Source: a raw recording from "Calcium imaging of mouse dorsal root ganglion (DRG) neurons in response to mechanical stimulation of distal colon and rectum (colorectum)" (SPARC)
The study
The authors keep mouse DRGs connected to the colorectum ex vivo, stimulate the colorectum mechanically (distension, mucosal shear) and then chemically (acidic hypertonic solution, inflammatory soup), and record which neurons respond and in which ganglia.

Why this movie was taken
It is one of many recordings in a survey of thoracolumbar and lumbosacral DRGs, not picked for its content, so it may be uneventful. It shows the L2 DRG of mouse 20200414 (female, 17.5 weeks, zymosan group; treatment not detailed). From the file name, the stimulus is fluid flow along the colorectal lining; onset times are not recorded. "Lyr1" is unexplained, possibly a focal level. VGLUT2 sensory neurons express GCaMP6f (brighter when calcium rises); widefield. Only a small share of DRG neurons serve the colon. Top: fluorescence, reduced in size. Bottom: same field, aligned, each spot's rise over baseline relative to its surroundings (black none, white 4%), lightly smoothed; it hides field-wide changes, and focus shifts, movement, debris or dust can light it up. 175 frames, about 35 s (timed from other recordings), one frame kept in 12, so brief events may be missed. Scale unknown.

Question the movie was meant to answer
Do any neurons in this ganglion change their calcium signal during mucosal shear of the colorectum, and if so where and when?

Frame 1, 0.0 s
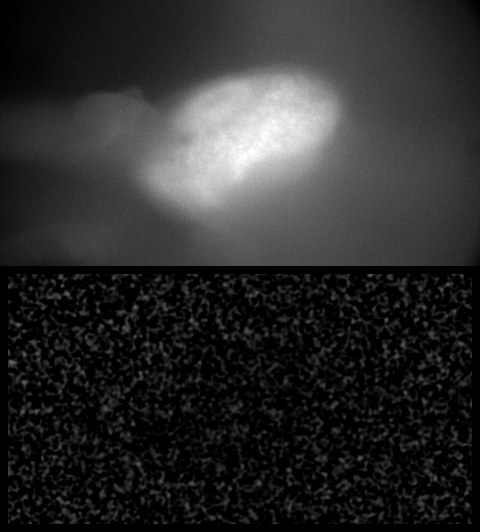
The L2 ganglion holds the cell bodies of sensory neurons whose single axon splits, one branch running to the periphery and the other to the spinal cord. Here the VGLUT2 neurons, a class that includes most DRG neurons, carry GCaMP6f, and their pooled resting fluorescence makes the ganglion a bright oval. Its fine mottling probably reflects packed somata blurred by out-of-focus light, while the dimmer strand leaving one end is probably nerve or root, where there are axons but few or no cell bodies.

The few neurons serving the colorectum would reach it from L2 mainly through the lumbar splanchnic nerves. Flow along the lining should open mechanically gated channels in sensitive endings, and the resulting spikes travel to the ganglion. A spike that invades the soma opens voltage-gated calcium channels, so GCaMP6f would brighten within a fraction of a second and fade over a second or so, longer after a train. A responder should therefore appear as a compact, soma-sized spot inside the ganglion.

For now no neuron stands out: the change map shows the same fine grain over the ganglion and the empty background, which is noise. The neurons hold resting calcium as far as this shows, though steady firing already included in the baseline would be hidden.

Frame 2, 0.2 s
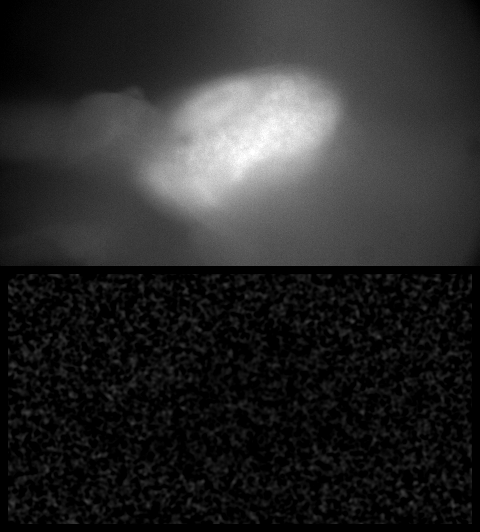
The L2 neurons stay at resting calcium over this fifth of a second. No soma-sized spot rises inside the ganglion, and its bright oval keeps the same resting GCaMP6f pattern. The grain in the change map is slightly fainter than before, but equally so over the ganglion and the empty background, so it is noise rather than neurons lowering their calcium.

The interval is long enough for GCaMP6f in a soma to begin brightening after a burst of spikes, so a strong burst in a well-focused neuron would probably have begun to show. A single spike, or a cell deep in the ganglion blurred by its neighbours' glow, could still be missed. Since the onset of flow is not recorded, the silence may simply mean that shear has not yet reached the colorectal endings, and it does not show that this ganglion lacks shear-sensitive neurons.

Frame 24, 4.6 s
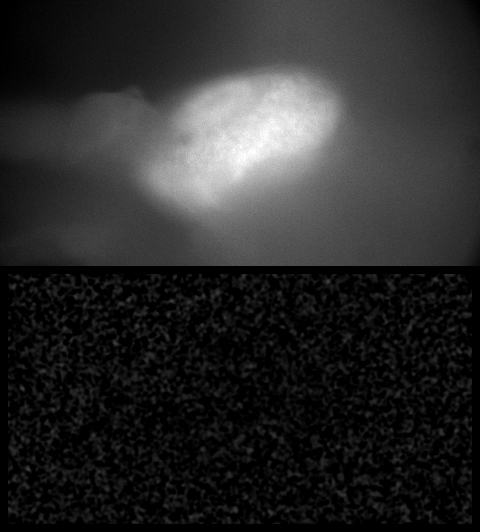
One neuron in the L2 ganglion probably fired during this interval. A compact, soma-sized spot, absent at 0.2 s, stands out strongly at 1.0 s, is dimmer at 1.6 s and is gone by 2.4 s. It lies within the ganglion's brightest part, near its indented margin. Staying in place while fading over about a second fits a GCaMP6f transient: a spike or short burst invades the soma, calcium enters through voltage-gated channels, and pumps and buffers then bring it down. Drifting debris would be expected to move. The rise nears the top of the 4% scale, and the cell's own change is probably larger, because widefield glow from neighbours dilutes it.

The spot does not return by 4.6 s, and its neighbours stay quiet, so the neuron was not firing steadily. This could be a brief response to the start of shear or spontaneous firing; without the flow onset, one transient cannot decide. Weak, diffuse patches near the ganglion–strand junction barely exceed noise and look unlike somata.

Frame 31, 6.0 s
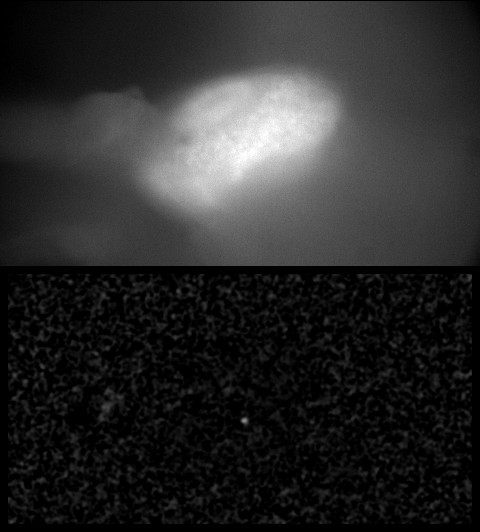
The same L2 neuron has probably fired again. A compact spot returns in the ganglion's brightest part by the indented margin, where the transient at 1.0 s was. It is absent through 5.2 s, clear at 5.8 s and still bright at 6.0 s, a rise over a few tenths of a second that fits spikes invading the soma and calcium entering faster than it is cleared. Recurrence at one place after nearly five seconds makes a passing particle less likely. It suggests intermittent discharge, either spontaneous or driven by flow, and without the onset time these cannot be separated.

No other soma in the ganglion lights up. A diffuse patch on the dim strand strengthens at 6.0 s beside a darkened area, and this pairing suggests slight tissue movement rather than firing axons. Because it overlaps in time with the spot, movement could contribute there too, though the spot is compact and shows no obvious dark partner.

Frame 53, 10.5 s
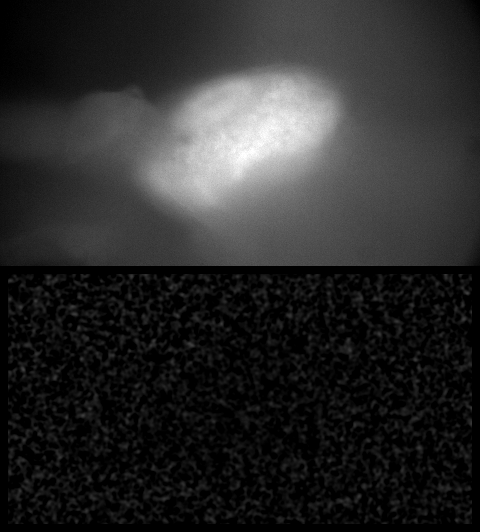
The same L2 neuron keeps discharging intermittently, now more often. Its second transient peaks near 6.4 s, is dimmer by 6.8 s and almost gone by 7.4 s, as expected when calcium is cleared after spikes stop. The compact spot is back at the same place by 8.2 s, dips near 8.6 s, climbs again to a second peak near 9.5 s and is gone by 10.1 s. The dip shows two overlapping bursts, the second starting before calcium from the first had cleared. Each is only about half to two thirds as strong as the transient at 6.4 s, so probably fewer spikes drove them.

The gap between onsets shortens from nearly five seconds to roughly two and a half, which could reflect growing drive from flow or simply irregular spontaneous firing. In other work, inflamed sensory neurons can fire without stimulation (PMC11017743), but the treatment here is not detailed.

The strand's diffuse patch stays weak while the spot glows from 8.2 to 9.7 s, which weakens the earlier concern that movement produced the spot. No other soma responds, so activity remains confined to one detectable neuron.

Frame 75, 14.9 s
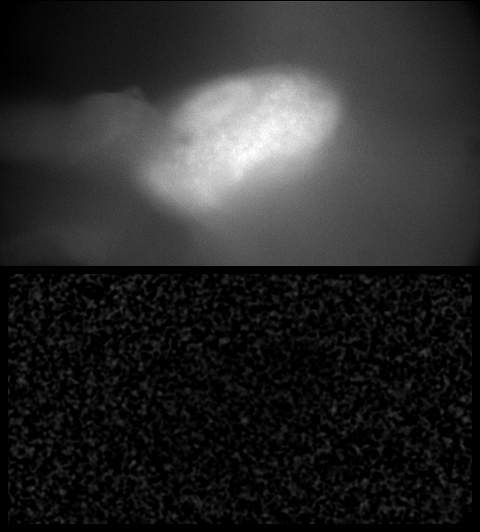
The neuron by the ganglion's indented margin keeps firing, but in shorter and weaker bursts. Its soma is at rest at 11.1 s, stands out as a compact spot at 11.5 and 11.7 s, and is back near rest by 12.1 s. The rise is a little under half that of the first two transients and lasts about half a second, which fits one or a few spikes and little calcium entry. A fainter spot at the same soma from 14.5 to 14.9 s is just above the grain, so a weaker discharge, perhaps a single spike, is probable there; an even weaker speck near 13.1 s cannot be told from noise.

The interval from the previous onset is a little over three seconds, within the range already seen, while the size of the bursts has fallen. Drive is therefore not growing. Irregular spontaneous firing, adaptation to continued flow, or flow that is weakening would each fit, and without stimulus timing these cannot be told apart.

No other soma has been recruited, and the faint patches around the strand are too diffuse to be cell bodies.

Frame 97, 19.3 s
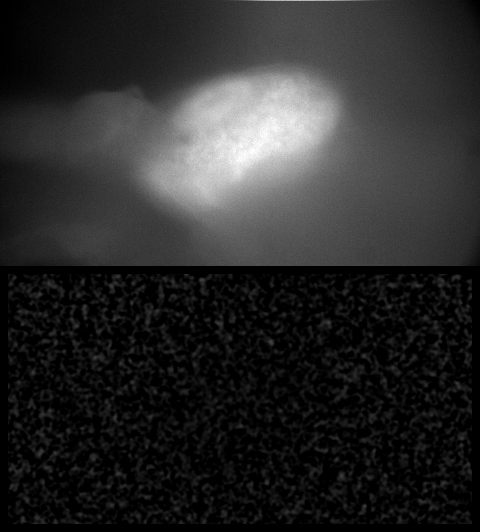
The neuron by the indented margin fires again in a brief, isolated burst. Its soma is at rest at 16.5 s, rises at 16.7 s, stands out as a compact spot at 16.9 s and is back at rest by 17.3 s. As at 11.5 s, the rise is a little under half that of the first two transients and short, fitting one or a few spikes whose calcium is soon cleared. A faint speck at its site near 15.5 s barely exceeds the grain and I would not count it. The neuron is therefore still active, at intervals of a few seconds, with small bursts separated by returns to resting calcium.

On the dim strand, a diffuse patch brightens beside a darker area from 15.7 s, is strongest at 16.5 to 16.7 s, and is followed nearby by a darkened area at 17.9 s. This swing both ways fits slight tissue movement better than calcium entering axons. The patch overlaps the soma's burst in time, but it also brightens when the soma is silent, and the spot is compact with no dark partner, so movement is a poor explanation for the burst. No other soma in the ganglion is clearly recruited.

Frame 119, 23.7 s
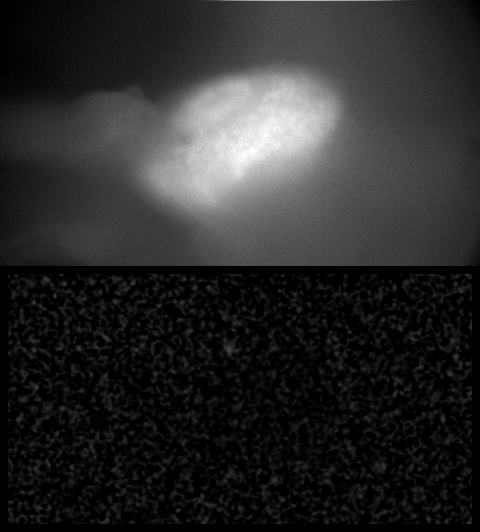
The neuron by the indented margin now fires one of its strongest bouts, and a close neighbour probably joins in. Its soma begins to brighten at 19.5 s, holds a high level from 19.7 to 20.3 s, falls by 20.7 s and is near rest at 21.1 s. This plateau, about as high as the first two transients and well above the bursts at 8.2 to 9.5 s, fits a spike train that lets calcium in about as fast as it is cleared. A smaller burst follows at 22.3 to 22.7 s. About three seconds separate these two onsets and the one before, so firing remains intermittent without a long pause.

A second, fainter spot lies just beside this soma. It appears at 20.3 to 20.7 s as the first cell's signal falls, and again at 21.7 to 22.3 s, when it stands alone at 21.9 to 22.1 s while the first cell is at rest. A spot that brightens without the first cell cannot be its blur, so a neighbouring, probably deeper neuron is likely firing on its own schedule.

Near the opposite margin a broader, diffuse patch is present from about 20 s through 23.7 s, with another near the strand junction. A deep, blurred neuron could cause them, but so could slight movement or focus change, so I would not count them.

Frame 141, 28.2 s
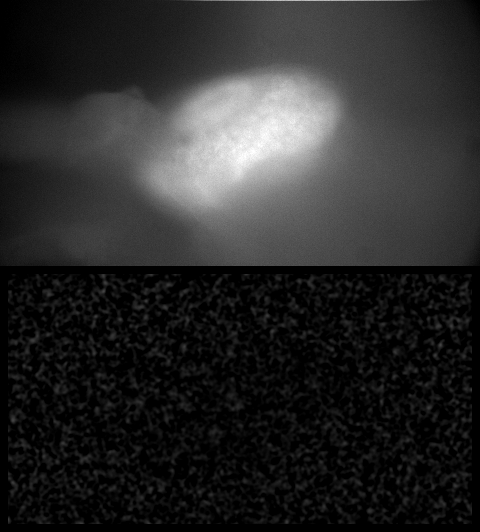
The neuron by the indented margin keeps firing in closely spaced bouts, again large ones. Its soma is at rest at 24.1 s, bright and compact at 25.1 s, and much dimmer by 25.9 s. It is dimly visible again at 26.6 to 26.8 s, bright at 27.4 s and at rest by 28.0 s. The slow climb to the second peak, over more than a second, suggests spikes spaced closely enough for calcium to summate before the final burst. Gaps between onsets are again about two to two and a half seconds, close to those just before, while burst size varies widely. This looks like irregular bursting, but pulsatile flow could also produce it.

The adjacent neighbour shows no clear rise of its own in this interval. The patch near the opposite margin is strongest near 24.1 s and lingers through 27.4 s, joined at 25.9 and 27.4 s by another near the strand junction; both are faint by 28.2 s. Fading together, they fit slight tissue or focus movement better than two neurons, and a small shift of the field at about 27.8 s supports this and may have sharpened the spot's last fall.

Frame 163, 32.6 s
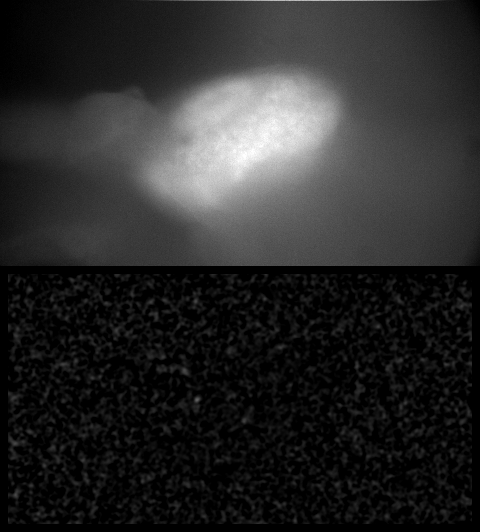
The neuron by the indented margin has dropped from large bursts to weaker, drawn-out activity. Its soma is slightly raised from about 28.4 s, with a small peak near 28.8 s and a clearer one at 30.2 s, does not return fully to rest between them, and reaches rest by 31.2 s. Two seconds of low, uneven signal fit scattered spikes, each adding a little calcium before the last has cleared. A faint return at 32.4 to 32.6 s, just above the grain, is probably another weak discharge.

Another neuron, deeper inside the ganglion toward the strand, is now a good candidate. A compact spot shows there from 29.2 to 29.8 s, fades by 30.6 s, returns at 31.8 s and stays up through 32.6 s. It is about the same size as the first neuron's spot, and the ganglion as a whole is almost still over this period, so whole-tissue movement does not explain it. It does lie beside a dark notch in the ganglion, and a diffuse patch on the strand brightens near 31.8 to 32.0 s, so some local movement remains possible. Nothing in the frames ties either cell to shear.

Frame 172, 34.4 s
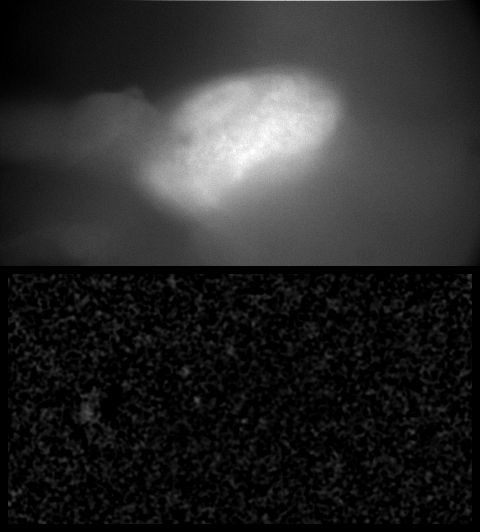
The candidate deeper in the ganglion toward the strand now looks more like a firing neuron, and I hold it as probable. Its compact spot strengthens after 32.6 s, is brightest from 33.0 to 33.4 s, and stays dimmer but present through 34.4 s. Nearly two seconds of raised signal in one place would fit a low-rate spike train that lets calcium in about as fast as the soma clears it. The strand's diffuse patch is absent at that peak and returns beside a darkened area only at 34.2 to 34.4 s, and the ganglion itself hardly moves, so movement explains the spot poorly.

Local movement remains possible: a fainter, broader spot near the ganglion's edge is present over much of the same period, and the candidate lies beside the dark notch. The neuron by the indented margin is at most weakly active near 33.0 s, rests from 33.4 to 34.0 s and is only starting to brighten at 34.4 s. The ganglion thus has one convincing, intermittently active neuron and, less certainly, this late one and the first cell's close neighbour seen earlier; none can be attributed to shear without flow timing.

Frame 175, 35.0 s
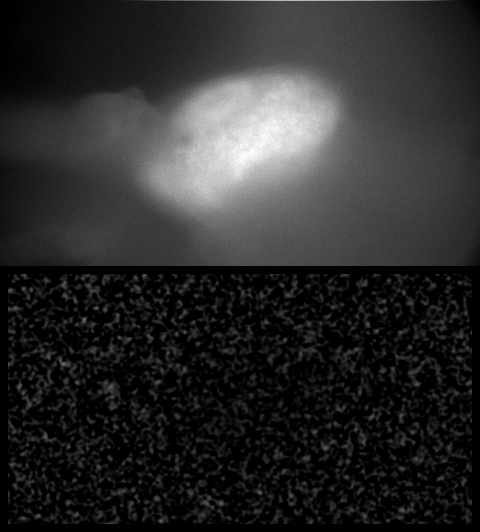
The neuron by the indented margin fires once more near the end of the recording. Its soma is at rest at 34.0 s, faint at 34.4 s, and stands out as a compact spot at 34.6 and 34.8 s, a rise over a few tenths of a second that fits spikes opening voltage-gated calcium channels. By 35.0 s the spot is lost. Its other small bursts also fell to a third or less within about 0.4 s, so calcium clearance could account for most of this, but the grain is stronger across the whole field in the last frame and could hide a remaining signal.

The candidate toward the strand fades toward the grain by 34.6 to 34.8 s, while its fainter neighbour near the ganglion's edge lasts to 34.8 s, so it stays probable but unconfirmed. The strand patch vanishes and partly returns without tracking the active soma, as movement would.

Over 35 s, one L2 neuron changes its calcium convincingly, in irregular bouts from about 0.6 s onward with no clear gap longer than about five seconds. Whether shear drives it, or whether it even serves the colorectum, cannot be decided without flow timing.

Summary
L2 sensory neurons carry colorectal signals from peripheral endings to the spinal cord. Spikes that invade the soma open voltage-gated calcium channels, and GCaMP6f brightens until calcium is cleared. Most labelled neurons in this ganglion showed no detectable change over 35 s. One neuron by the indented margin fired intermittently from start to finish, seen as a compact spot in a fixed place. Its large bouts peaked near 1.2, 6.4, 20.3, 25.1 and 27.4 s, with smaller ones near 8.2–9.5, 11.7, 16.9, 22.5, 30.2 and 34.6 s. Weaker rises near 14.7, 28.8 and 32.4 s are probable. Most bouts faded within about a second, and clear bouts were never more than about five seconds apart, so the neuron varied its burst size more than it paused. A fainter spot directly beside it, at 20.3–20.7 and 21.7–22.3 s, is probably a neighbouring neuron. Another spot toward the strand, at 29.2–29.8 s and from 31.8 to 34.4 s, is probably a third, though local movement is not excluded. Diffuse patches on the strand did not track the active soma and recurred about once a second, so they look like pulsatile movement.

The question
The movie answers this partly. One neuron, in the brightest part of the ganglion beside its indented margin, changes its calcium signal repeatedly: clear at 1.2, 6.4, 11.7, 16.9, 20.3, 22.5, 25.1, 27.4, 30.2 and 34.6 s, at rest at 3.0, 16.3 and 31.4 s. Two more are probable: its close neighbour, best seen alone at 21.9 s, and a cell toward the strand, brightest at 33.2 s. Whether shear causes any of this is not shown: flow onset is unknown and the first transient comes within a second of the start. A specific shear response is doubtful for the main cell, because a spot at the same place also fires irregularly in this ganglion's other recordings, including two probably made during distension. Silent neighbours may include deep, blurred or weakly firing cells, and a response across the whole ganglion would be hidden.

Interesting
1. The main neuron behaves as an ongoing, irregular discharger more than as a shear detector. In other work, colorectal mucosal afferents are generally silent at rest, answer stroking with a brief burst, do not respond to distension, and are rare in the splanchnic supply of the mouse (PMC6288476). This cell fires throughout, and also in the probable distension recordings. Its bouts show no rhythm beyond chance. Spontaneous firing, perhaps promoted by inflammation, is the simplest guess. Confidence is moderate. Recording before any stimulus, then with the colorectal nerve blocked, would test it.

2. The neuron's close neighbour brightens both as the first cell's bout ends and, a second later, alone, yet stays dark through most other bouts. In other work, colonic inflammation increases gap-junction coupling among satellite glia, and between neurons in only a minority of cases (PMC4602093). Here any coupling looks weak and inconsistent, so chance overlap or shared input is as likely. Confidence is low. A larger set of full-rate bouts, with and without gap-junction blockers, would test it.

3. The candidate toward the strand stays raised for over two seconds, unlike the first cell's mostly brief bouts. In this kind of preparation single spikes give transients lasting one to two seconds, which summate as firing rises above about one spike every two seconds (PMC6513768), so a low-rate train would suffice. It could be a slowly adapting or delayed responder. Confidence is low. Longer recordings with repeated, logged shear and colorectal retrograde tracing would test it.

